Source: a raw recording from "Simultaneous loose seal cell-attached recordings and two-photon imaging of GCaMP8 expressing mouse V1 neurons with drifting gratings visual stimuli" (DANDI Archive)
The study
The authors test how quickly and sensitively green calcium sensors (jGCaMP8s/m/f, jGCaMP7f, XCaMP-Gf) report action potentials, by imaging layer 2/3 of mouse primary visual cortex while recording one neuron with a loose-seal pipette.

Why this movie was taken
It is one of many such recordings, not chosen for what it shows, and may be uneventful. Lightly anaesthetised male mouse 472182, AAV-delivered jGCaMP8s, logged depth 128 µm. The sensor brightens as calcium rises with firing, in cell bodies and neuropil. The recorded pyramidal neuron is about 23% from the left and 40% from the top of each panel. Top: fluorescence. Bottom: dF/F of the same field against each pixel's 25th percentile, black -15.5%, white +125%. Pixels 0.42 µm. Full-field gratings (1 Hz) drift for 2 s every 4 s from 1.7 s, directions in order: 225, 90, 0, 270, 270, 180, 270, 180, 135, 225, 270, 315, 315, 90, 180°. Clip 0 to 59.52 s, 243 frames, each averaging 30 raw frames (about 0.25 s), so faster changes are blurred. Motion-corrected by the authors, smoothed, no bleaching correction. No spike times are listed for this file.

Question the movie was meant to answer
Does fluorescence change in the recorded neuron, other cell bodies or neuropil, when, and is it related to the gratings?

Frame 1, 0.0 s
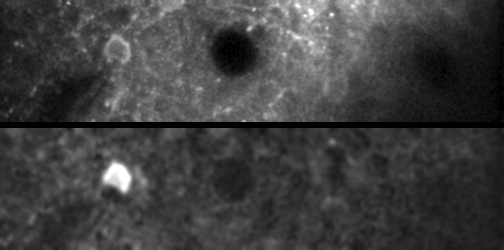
This is layer 2/3 of mouse visual cortex, where pyramidal cell bodies sit in a neuropil of dendrites, axons and synapses. When a neuron fires, voltage-gated channels admit calcium, which binds jGCaMP8s and brightens it. Pumps and buffers then clear the calcium, so fluorescence reports recent spiking. Many cells here are known to prefer particular directions of motion. The drifting gratings will test whether the recorded neuron, other somata or the neuropil respond, and to which directions.

The recorded neuron appears as a ring because the sensor fills the cytoplasm and is largely kept out of the nucleus. The large dark disc is probably a blood vessel in cross-section, which contains no sensor. A dark wedge that tapers toward the recorded soma is probably the pipette or its shadow. Fine bright puncta and strands are neurites, and other somata are only faintly outlined.

The recorded neuron already has high calcium, with dF/F near the top of the scale, while the neuropil is only moderately raised, by about 20%. The first grating is still 1.7 s away, so this is probably spontaneous firing, or the tail of spikes before the clip. Activity provoked by the pipette is also possible. The dark crescent along the soma's lower edge is a patch that does not share the neuropil's rise.

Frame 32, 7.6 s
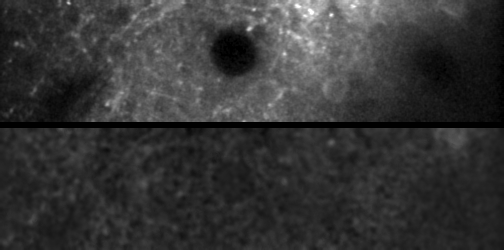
The recorded neuron clears its opening calcium load while network activity passes to other cells. Its excess over the surrounding neuropil halves by about 1.0 s, shows a small shoulder at 1.5 s, probably from a few more spikes, and is gone by about 3.9 s. The shoulder still precedes the first grating, and the neuron shows no new rise to 225° or 90°, though single spikes could be missed. Another cell beyond the vessel fires alone at 0.2 s and decays within about 1 s, also before any grating.

Neuropil calcium starts to rise at 1.5 s, just before 225°, and climbs to about 35% during it, probably as many axons and dendrites are activated together. The sensor-free vessel stays dark, arguing against stray stimulus light. A soma above and right of the vessel fires strongly at 2.5 s. A second, far beyond the vessel, starts at 2.7 s while the grating is drifting and is still bright at 3.9 s, so this is not an off response.

During 90° neuropil rises in two waves, at 6.1 and 7.1 s, reaching about 21 and 27%. A soma against the vessel joins the first, and an elongated, dendrite-like structure near the recorded neuron is brightest between them, at 6.9 s. The 1 s spacing matches the 1 Hz drift, which suggests input on each cycle, but one trial cannot establish it.

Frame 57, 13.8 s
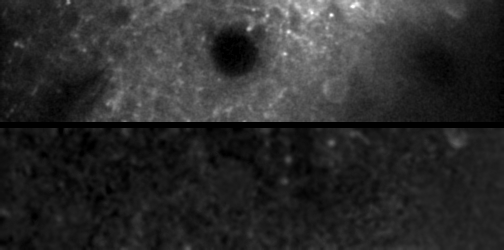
The local network responds strongly to the 0° grating. Neuropil calcium is at baseline at 9.6 s, just before onset, begins to climb by 10.1 s, and holds a plateau of about 33% from 10.6 to 11.1 s. It has weakened at 11.8 s, just after offset, and is nearly gone by 12.3 s. This timing suggests visually driven input to many axons and dendrites, although an anaesthesia-related network up state could coincide by chance. The single plateau shows no clear cycle-by-cycle modulation.

A small structure about 15 µm from the recorded neuron flares first, at 10.1 s, probably a neurite or part of another cell. A soma right of the vessel brightens at 10.8 s, and one at the far upper edge is strongest at 11.1 s and decays slowly. The ring-shaped soma and another nearby stay dark against active neuropil, so they probably fired little. The recorded neuron shows no rise distinguishable from its surroundings.

At 12.5 s, about 0.8 s after offset, a soma at the field edge above and left of the vessel fires alone in quiet neuropil, then returns to baseline by 13.8 s. This could be an off response or spontaneous firing. The 270° grating has only just begun, so the quiet neuropil says nothing about its effect yet.

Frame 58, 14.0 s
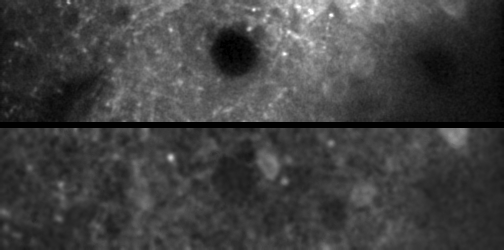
The local network switches from quiet to active within about 0.3 s of the 270° grating's onset at 13.7 s. Neuropil calcium rises across most of the field between these neighbouring frames, by nearly 20%, probably as visual input drives many axons and dendrites. jGCaMP8s is known to be fast enough to follow such an onset. The vessel interior stays dark.

Individual cells stand out above this rise. A soma against the vessel's upper right side and another farther right brighten, probably because they have begun spiking. A soma at the far upper edge jumps about fourfold. Its slight elevation at 13.8 s was a residue of its strong activity during 0°, so it gives no sign of firing ahead of the others. The ring-shaped soma remains dark again, suggesting little firing.

Left of the vessel, one punctum brightens sharply, perhaps an axonal bouton or a dendritic spine, and an elongated, dendrite-like structure beside the recorded neuron rises modestly. The recorded soma itself does not exceed its surroundings.

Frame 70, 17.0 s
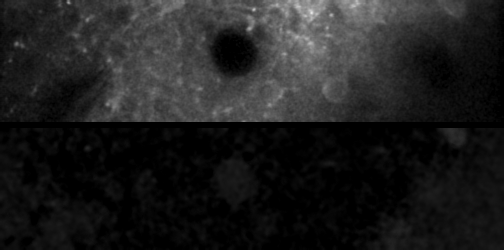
The local network responds to 270° in two waves, then falls quiet. Neuropil calcium drops by 14.5 s, rises again at 15.0 s, is weaker at 15.5 s and low by 16.0 s, just after offset at 15.7 s. Peaks about 1 s apart match the 1 Hz drift, so passing bars may drive synchronous input on each cycle, though two peaks could also be network fluctuations.

Somata follow different time courses. The cell beside the vessel fades by 14.5 s, whereas the upper-right one stays high, is brightest near 15.0 s, and decays over the next 2 s, suggesting sustained firing. A cell at the upper edge, just above the vessel, flares at 15.5 s, before offset. It lies about 20 µm from the cell that fired after the 0° grating, so it is a different neuron. A structure at the lower right edge is active from 15.0 to 16.0 s. The recorded neuron shows no distinct rise.

By 17.0 s neuropil is about 13% below its baseline value, leaving the vessel relatively bright. Somata stand out more clearly because less light comes from the active neuropil around them, so few local axons and dendrites are probably firing.

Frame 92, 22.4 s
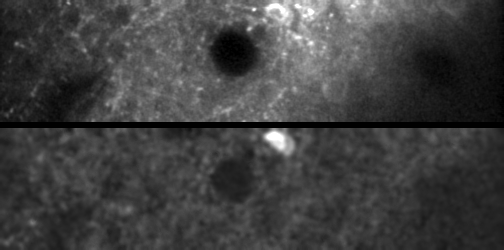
The network responds later and from a lower baseline to the repeated 270° grating (17.7 to 19.7 s), then becomes active during 180°. Neuropil starts about 12% below its baseline value, lifts only back to about -4% at 18.0 s, dips, and then makes a clearer wave at 18.9 to 19.2 s that reaches about 12%. The rise from trough to peak is therefore similar to the first presentation, but it comes about 1.5 s after onset instead of 0.3 s. Adaptation or a more hyperpolarised network state may have delayed recruitment.

The previously silent ring-shaped soma brightens modestly at 18.7 s, just before this wave, probably from a few spikes. Between gratings, at 20.7 s, a soma at the upper edge left of the vessel rises weakly; by 21.4 s a thin neurite is active before 180° begins.

A soma above and right of the vessel starts firing at 22.1 s, ahead of most of the neuropil, and reaches the top of the scale at 22.4 s, suggesting a burst of spikes. By then neuropil calcium is broadly raised around the dark vessel. The recorded neuron still shows no distinct rise.

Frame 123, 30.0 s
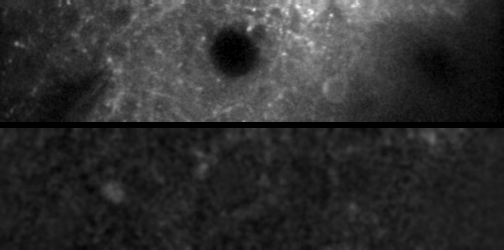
The network peaks through 180°, falls quiet, then responds again to 270°. Neuropil calcium holds near 30% from 22.6 to 23.6 s. The soma that was saturated at 22.4 s fades, while another, farther right, reaches the top of the scale by 23.1 s, so firing moves between cells within one grating, perhaps with drift phase. At 23.1 s a structure only about 8 µm across flares against the recorded neuron's lower edge and decays over 1.5 s, but the recorded soma itself does not rise. It is probably part of a neighbouring cell lying mostly out of the plane. By 24.8 s only weak somatic signals remain, as calcium is cleared.

The ring-shaped soma saturates at 25.8 s, right at 270° onset and before the neuropil wave, which reaches 23% at 26.1 s. Calcium also fills its attached dendrite, probably because spikes propagate back into it and open calcium channels. Firing so early may be visual or coincidental: this cell stayed dark in the first 270° presentation and rose modestly in the second. A weaker neuropil wave follows at 27.1 s, when the edge cell left of the vessel that fired alone at 12.5 s fires again.

At 29.8 to 30.0 s, as the second 180° begins, the structure below the recorded soma brightens weakly while neuropil is near baseline. The recorded soma again does not.

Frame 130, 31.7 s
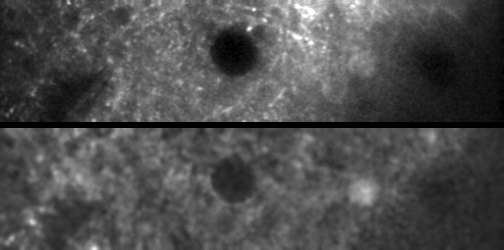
The second 180° grating (29.7 to 31.7 s) drives the network in two waves, with the second much stronger. Neuropil calcium rises modestly at 30.5 s, nearly returns to baseline by 31.2 s, then climbs through 31.5 s to a field-wide high at 31.7 s, around offset. Waves about 1 s apart again fit the 1 Hz drift, though slow network fluctuations could look similar. The weak start and strong finish suggest that recruitment depends on network state as well as the stimulus.

One soma right of the vessel follows both waves: it brightens at 30.5 to 31.0 s along with a process extending from it, weakens at 31.2 s, and is brightest at 31.7 s, probably from renewed spiking. The ring-shaped soma, active at 26.1 s, does not stand out, and merges into the brighter neuropil around it.

The weak signal below the recorded neuron fades by 30.5 s, before the main wave, and the neuron itself shows no rise distinct from its neuropil.

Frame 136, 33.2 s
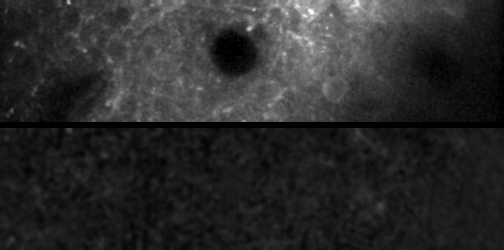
The network falls quiet after 180° ends at 31.7 s, but not in one step. Neuropil calcium drops steeply by 32.0 s and is near baseline by 32.2 s, as synchronous firing stops and calcium is cleared. The active soma right of the vessel declines more slowly, remaining faintly raised at 32.2 s, probably because it began with a larger calcium load or fired slightly longer.

At 32.5 s, with no grating drifting, neuropil rises weakly and individual neurites flare: a short, dendrite-like segment below and left of the vessel, and others toward the left edge. They fade over about 0.5 s. This looks spontaneous or like a late off response. Coming about 0.8 s after the previous wave, it weakens the case that roughly 1 s spacing means drift locking.

The small structure about 15 µm from the recorded neuron that flared early in the 0° grating joins this event. The recorded soma itself shows no distinct rise. A few puncta right of the vessel brighten at 33.0 s, and by 33.2 s the field is at baseline, before 135° begins.

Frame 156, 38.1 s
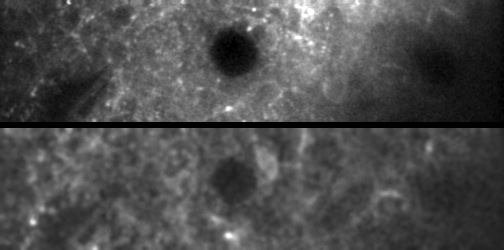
The network responds only weakly to the 135° grating (33.7 to 35.7 s), then becomes active early in the second 225°. A cell at the upper edge left of the vessel starts to brighten at 33.4 s, before 135° begins, saturates by 33.7 s and is fading at 33.9 s, so its firing is not a response to the grating. Neuropil makes one small wave of about 12% at 34.2 to 34.4 s and is back at baseline by 34.9 s.

After offset, neuropil rises again from 36.4 s to about 15%, and the edge cell above and left of the vessel that fired after 0° fires again at 36.6 s with no grating running. Two adjacent puncta below and left of the vessel, at the site of the dendrite-like segment active at 32.5 s, are brightest at 37.4 to 37.6 s, just before 225°. This looks like spontaneous local calcium entry in one dendrite or axon.

At 38.1 s, 0.4 s into 225°, neuropil calcium jumps to about 30%, as in the first 225°, consistent with visual drive building on activity already rising. The soma against the vessel's upper right brightens, probably from spiking, and a punctum below the vessel flares. The recorded neuron does not stand out.

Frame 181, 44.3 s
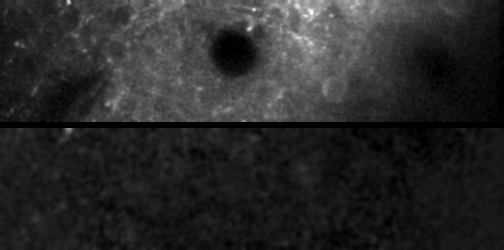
The second 225° grating drives the local network in two waves, at 38.1 s and, more strongly, at 39.1 s, 1.4 s after onset, when neuropil calcium reaches about 34% across most of the field. The soma against the vessel's upper right climbs to the top of the scale, probably from a burst of spikes, and its neighbour above the vessel is also active. The cell that fired in the first 225° lies about 10 µm away, farther from the vessel, and stays silent here, so different neurons carry the two presentations.

By 40.1 s, 0.4 s after offset, the brighter cell has lost most of its signal while its neighbour remains slightly raised, having fired later. Both reach baseline by 41.3 s as calcium is cleared, although neuropil stays near 15 to 20%.

The fourth 270° grating (41.7 to 43.7 s) again evokes two waves, at 42.1 and 43.1 s, reaching about 29 and 25%. They add only 10 to 15% to neuropil that was already raised, and the soma against the vessel joins the first weakly. By 44.3 s the field is quiet. Peaks near 0.4 and 1.4 s after onset in both gratings fit input on each 1 Hz cycle. The recorded neuron shows no distinct rise.

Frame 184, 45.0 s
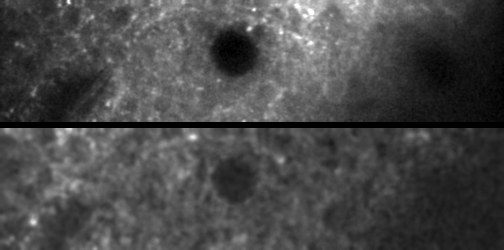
The network becomes active with no grating on the screen: 270° ended at 43.7 s and 315° does not begin until 45.7 s. Neuropil calcium is near baseline at 44.5 s, rises by 44.8 s, most clearly on the left, and is higher and more widespread by 45.0 s, with the vessel interior staying dark. Many axons and dendrites were probably recruited together in a spontaneous up state, as is common under light anaesthesia, though a late off response is possible.

At about 28%, this event is as large as many of the rises during gratings. A single rise during a grating therefore cannot be assigned to the stimulus with confidence, even though neuropil has so far been higher during most gratings than in the gaps before them. In other layer 2/3 recordings, stimulus-independent neuropil fluctuations are likewise coherent across the field, more so under light anaesthesia than in quiet wakefulness [PMC5519560].

A few puncta flare above the neuropil, near the left edge and on either side of the vessel, but no soma clearly bursts. The recorded neuron does not stand out, and the ring-shaped soma stays dark.

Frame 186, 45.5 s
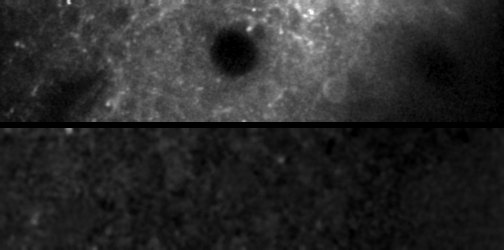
The spontaneous population event ends abruptly, and the network is quiet before 315° begins at 45.7 s. Neuropil calcium loses most of its rise by 45.3 s and is near baseline by 45.5 s, so the whole event lasted under about 1 s. Such a steep, field-wide fall suggests that many axons and dendrites stopped firing almost together, after which pumps and buffers cleared their calcium. This fits a brief up state, although a late off response remains possible.

A punctum near the left edge and one right of the vessel recover more slowly and are still slightly raised at 45.5 s. These neurites probably had larger local calcium loads or fired a little longer. A spot at the upper left edge is also bright, but it has been raised since before this event, so it is not part of the recovery.

The recorded neuron falls with its surroundings and shows no separate signal. The ring-shaped soma becomes clearer without a dF/F rise because the neuropil around it fades, not because it fires.

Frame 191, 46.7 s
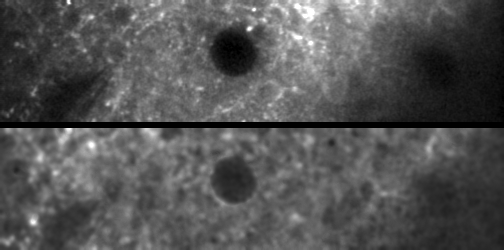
The network turns on about 0.8 s into the 315° grating, which began at 45.7 s, and one cell leads. A soma above and right of the vessel rises faintly at 46.0 s and more clearly at 46.2 s, probably from a few spikes, while neuropil calcium is still near baseline. At 46.5 s a punctum against the vessel flares briefly, a branched neurite far to the right brightens, and neuropil begins to rise. By 46.7 s calcium is high across the whole field, at about 37%.

This recruitment is slower than at the first 270° or second 225°. The network may have been refractory after the spontaneous event, or the rise may be another up state, so visual drive is not proven.

The recorded soma does not exceed its surroundings. The ring-shaped soma stays relatively dark against the active neuropil.

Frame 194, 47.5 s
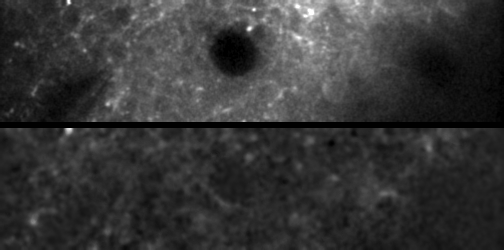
The network shuts down while the 315° grating is still drifting; it runs until 47.7 s. Neuropil calcium has clearly dropped by 47.0 s, is near baseline by 47.2 s and stays there at 47.5 s, so this wave lasted under about 1 s. Its steep, nearly field-wide fall resembles the end of the event before the grating, suggesting that many axons and dendrites again stopped firing together. That favours a brief up state, although a response to one drift cycle followed by inhibition or adaptation could also fit.

A few cells outlast or follow the wave. A diffuse, rounded signal right of the vessel, probably a soma slightly out of focus, stands out at 47.2 s and fades by 47.5 s, when a neurite farther right brightens. The left-edge punctum clears slowly, whereas the upper-left edge spot stays bright even in quiet neuropil: either sustained calcium or an edge-alignment effect. The recorded neuron falls with its surroundings and shows no separate response.

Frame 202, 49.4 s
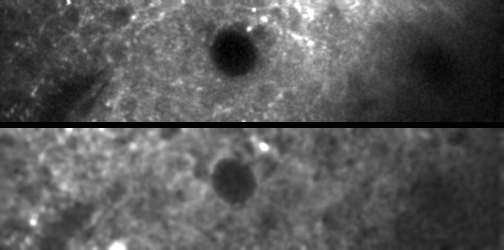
One cell fires alone in a silent network, then the whole field activates with no grating running (47.7 to 49.7 s). At 48.5 s a soma against the vessel's left side brightens strongly, and calcium also fills its processes, probably through back-propagating spikes. It stays high at 48.7 s while neuropil is at its lowest, so it seems to have fired with little local population activity. It has nearly faded by 49.2 s. A perivascular astrocyte is possible, but such signals typically last seconds, so a spiking neuron fits better.

By 49.2 s neuropil calcium is broadly raised, and by 49.4 s it is higher, especially on the left, while the vessel stays dark. A soma at the lower edge and a punctum above the vessel saturate, but several somata stay dark, showing selective recruitment. This second event between gratings strengthens the up-state reading, though both follow offset by over 1 s, so a late rebound remains possible. The recorded neuron shows no separate rise.

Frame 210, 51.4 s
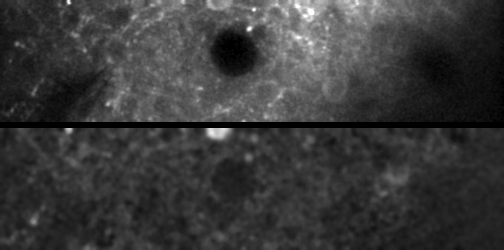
The second 315° grating (49.7 to 51.7 s) arrives while the network is already active. Neuropil calcium has slipped to about 29% at 49.9 s, climbs again to 38% at 50.2 s, 0.5 s after onset, and then winds down to about 11% by 51.4 s. The renewed rise comes at about the delay of the first wave in several other gratings, so visual drive probably adds to and prolongs an up state already under way, though up states also vary in duration and the two contributions cannot be separated here.

Firing also passes between cells. The lower-edge soma loses its signal by 50.2 s; by 50.4 s a soma at the upper edge, just above the vessel, reaches the top of the scale. Its signal falls and recovers once before 51.4 s, while neuropil declines, which suggests repeated spiking rather than one burst with slow clearance. This is the position of the cell that fired late in the first 270°, so that neuron is not confined to one direction. A diffuse, possibly somatic signal far right of the vessel appears at 51.4 s. The recorded neuron follows its surroundings without a distinct response.

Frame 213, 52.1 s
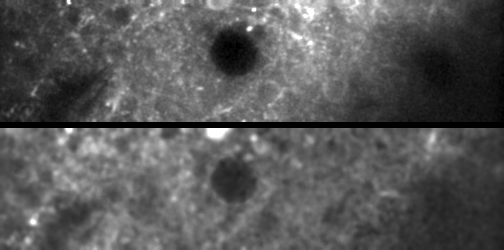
The network enters another population event around the end of the second 315° grating. Neuropil calcium lifts slightly by 51.6 s, just before offset at 51.7 s, then rises steeply to 51.9 s and higher still at 52.1 s with no grating running. The rise is again strongest on the left, and the vessel stays dark. Many axons and dendrites have probably been recruited together in a new up state. A late-cycle or off response is possible, but the first 315° offset at 47.7 s was followed by over a second of quiet neuropil, so no consistent off response is evident.

The upper-edge soma climbs from its dip at 51.4 s back to saturation by 51.6 s, ahead of most of the neuropil rise, so it is still spiking. A left-edge punctum and a thin neurite far right of the vessel also brighten, while the diffuse signal there at 51.4 s has faded. The recorded neuron does not exceed its surroundings.

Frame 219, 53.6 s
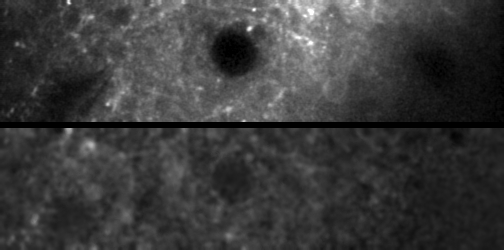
The population event after the grating subsides only part way before a small echo. Neuropil calcium falls from 41% at 52.1 s to about 19% by 52.6 s, as many axons and dendrites stop firing, and holds there instead of returning to baseline. At 53.1 s it lifts slightly to about 23%, mainly on the left, and the two neurites far right of the vessel that were active at 52.1 s reappear. This probably reflects brief re-recruitment of some of the same inputs. By 53.9 s neuropil is near 11%, just after 90° begins. With no grating running, the 1 s spacing again shows that such intervals need not come from drift.

The upper-edge soma drops from saturation at 52.1 s to about half by 52.6 s and is faint by 53.4 s. Such clearance within about half a second supports continued spiking earlier. A small ring-like signal above and left of the recorded neuron, possibly a small soma or curled neurite, outlasts the echo and remains raised at 53.6 s, just before 90° begins. The recorded neuron shows no distinct rise.

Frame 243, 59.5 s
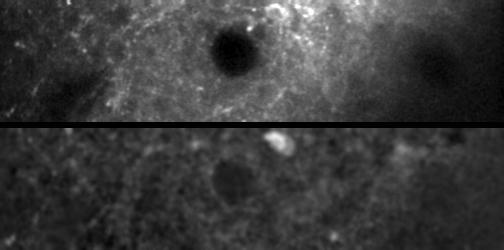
The network is driven in two waves by 90° (53.7 to 55.7 s), falls silent, then partly re-engages during the last 180° grating. Neuropil calcium jumps from about 11% to 28% at 54.1 s, 0.4 s after onset, dips to 15% at 54.6 s and reaches 28% again at 55.1 to 55.3 s. These times match the two waves of the first 90° trial, which favours input on each 1 Hz cycle. Firing passes between cells: a soma at the edge just above the vessel saturates at 54.6 s, and the edge cell farther left that fired alone at 12.5 s does so at 55.1 s.

At 56.6 and 57.6 s neuropil falls below even the sensor-free vessel in dF/F, probably a down state with very little input. By 58.5 s, 0.8 s into 180°, neuropil has recovered to about 15%. The soma above and right of the vessel fires at 58.5 s and again from 59.0 s, and is brighter at 59.5 s as neuropil weakens, implying renewed spiking. This cell was also active in both earlier 180° trials and the first 225°, but not in the four 270° trials, so it may prefer directions near 180°.

The recorded neuron shows no distinct rise, leaving its opening transient as its only clear event. Neuropil and other somata respond in many trials, but also without gratings.

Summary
In layer 2/3, spikes and synaptic input admit calcium, which brightens jGCaMP8s until buffers and pumps clear it. The recorded neuron began with a large calcium load at 0.0 s, before any grating, and returned to baseline by 3.9 s. Neuropil calcium, pooled from many axons and dendrites, then rose and fell repeatedly across the field. It averaged about 16% during gratings and 6% between them, and exceeded the preceding 2 s in 13 of 15 presentations, often in two waves near 0.4 and 1.4 s after onset. Responses varied: the second 270° gave only a late wave at 19.2 s, and 135° a small one. Similar events also came without gratings, weakly at 1.5, 32.5 and 36.4 s and strongly at 45.0, 49.2 and 52.1 s. The network therefore probably combines visual drive with spontaneous up states. Individual somata fired selectively: one above and right of the vessel saturated at 22.4 s, the ring-shaped soma and its dendrite at 25.8 s, and a cell left of the vessel fired in quiet neuropil at 48.5 s. Neuropil was very low at 56.6 to 57.6 s, then partly recovered.

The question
The movie answers most of it. Fluorescence clearly changes in the recorded neuron, but only in the opening transient (0.0 s, with a shoulder at 1.5 s), which precedes the first grating and so was not driven by one in this clip. After 5 s it never rises more than about 6% above its surroundings. In two other recordings from this dataset with logged spikes, bursts of three or more usually gave clear rises of 25% or more, whereas single spikes were often lost, so this neuron probably fired no later burst but may have fired single spikes. A flare at 23.1 s against its lower edge is a separate structure. Neuropil is related to the gratings on average, as in other V1 recordings, where it responds more reliably than nearby cells [PMC5519560]. Single trials are unreliable, as the events at 45.0 and 49.2 s show. Other somata change clearly, but too few repeats were made to establish tuning.

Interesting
1. The recorded soma nearly disappears into the neuropil after its first transient (compare 0.0 and 44.3 s). It may have low resting calcium and fire rarely, with the opening burst perhaps provoked by the pipette. Fairly sure of the dimming, since the field does not shift; unsure of the cause. Test with the loose-seal voltage trace and a structural marker.

2. Brief population events occur without gratings, and different somata lead or outlast them (48.5 to 52.1 s). This suggests up states recruiting changing subsets of cells. Fairly sure of the events, less of the mechanism. Test with local field potential or EEG, long blank-screen periods and faster frames.

3. A soma above and right of the vessel was active in all three 180° trials (strongly at 22.4 and 59.5 s) and in the first 225°, weakly in one 315°, and in none of the four 270° trials. It may prefer directions near 180°. A neighbour about 10 µm away behaved differently, peaking in the second 225° (39.1 s). Low to moderate confidence, because the second 225° failed. Test by tracking both outlined cells over many randomised repeats, subtracting neuropil and including blanks.

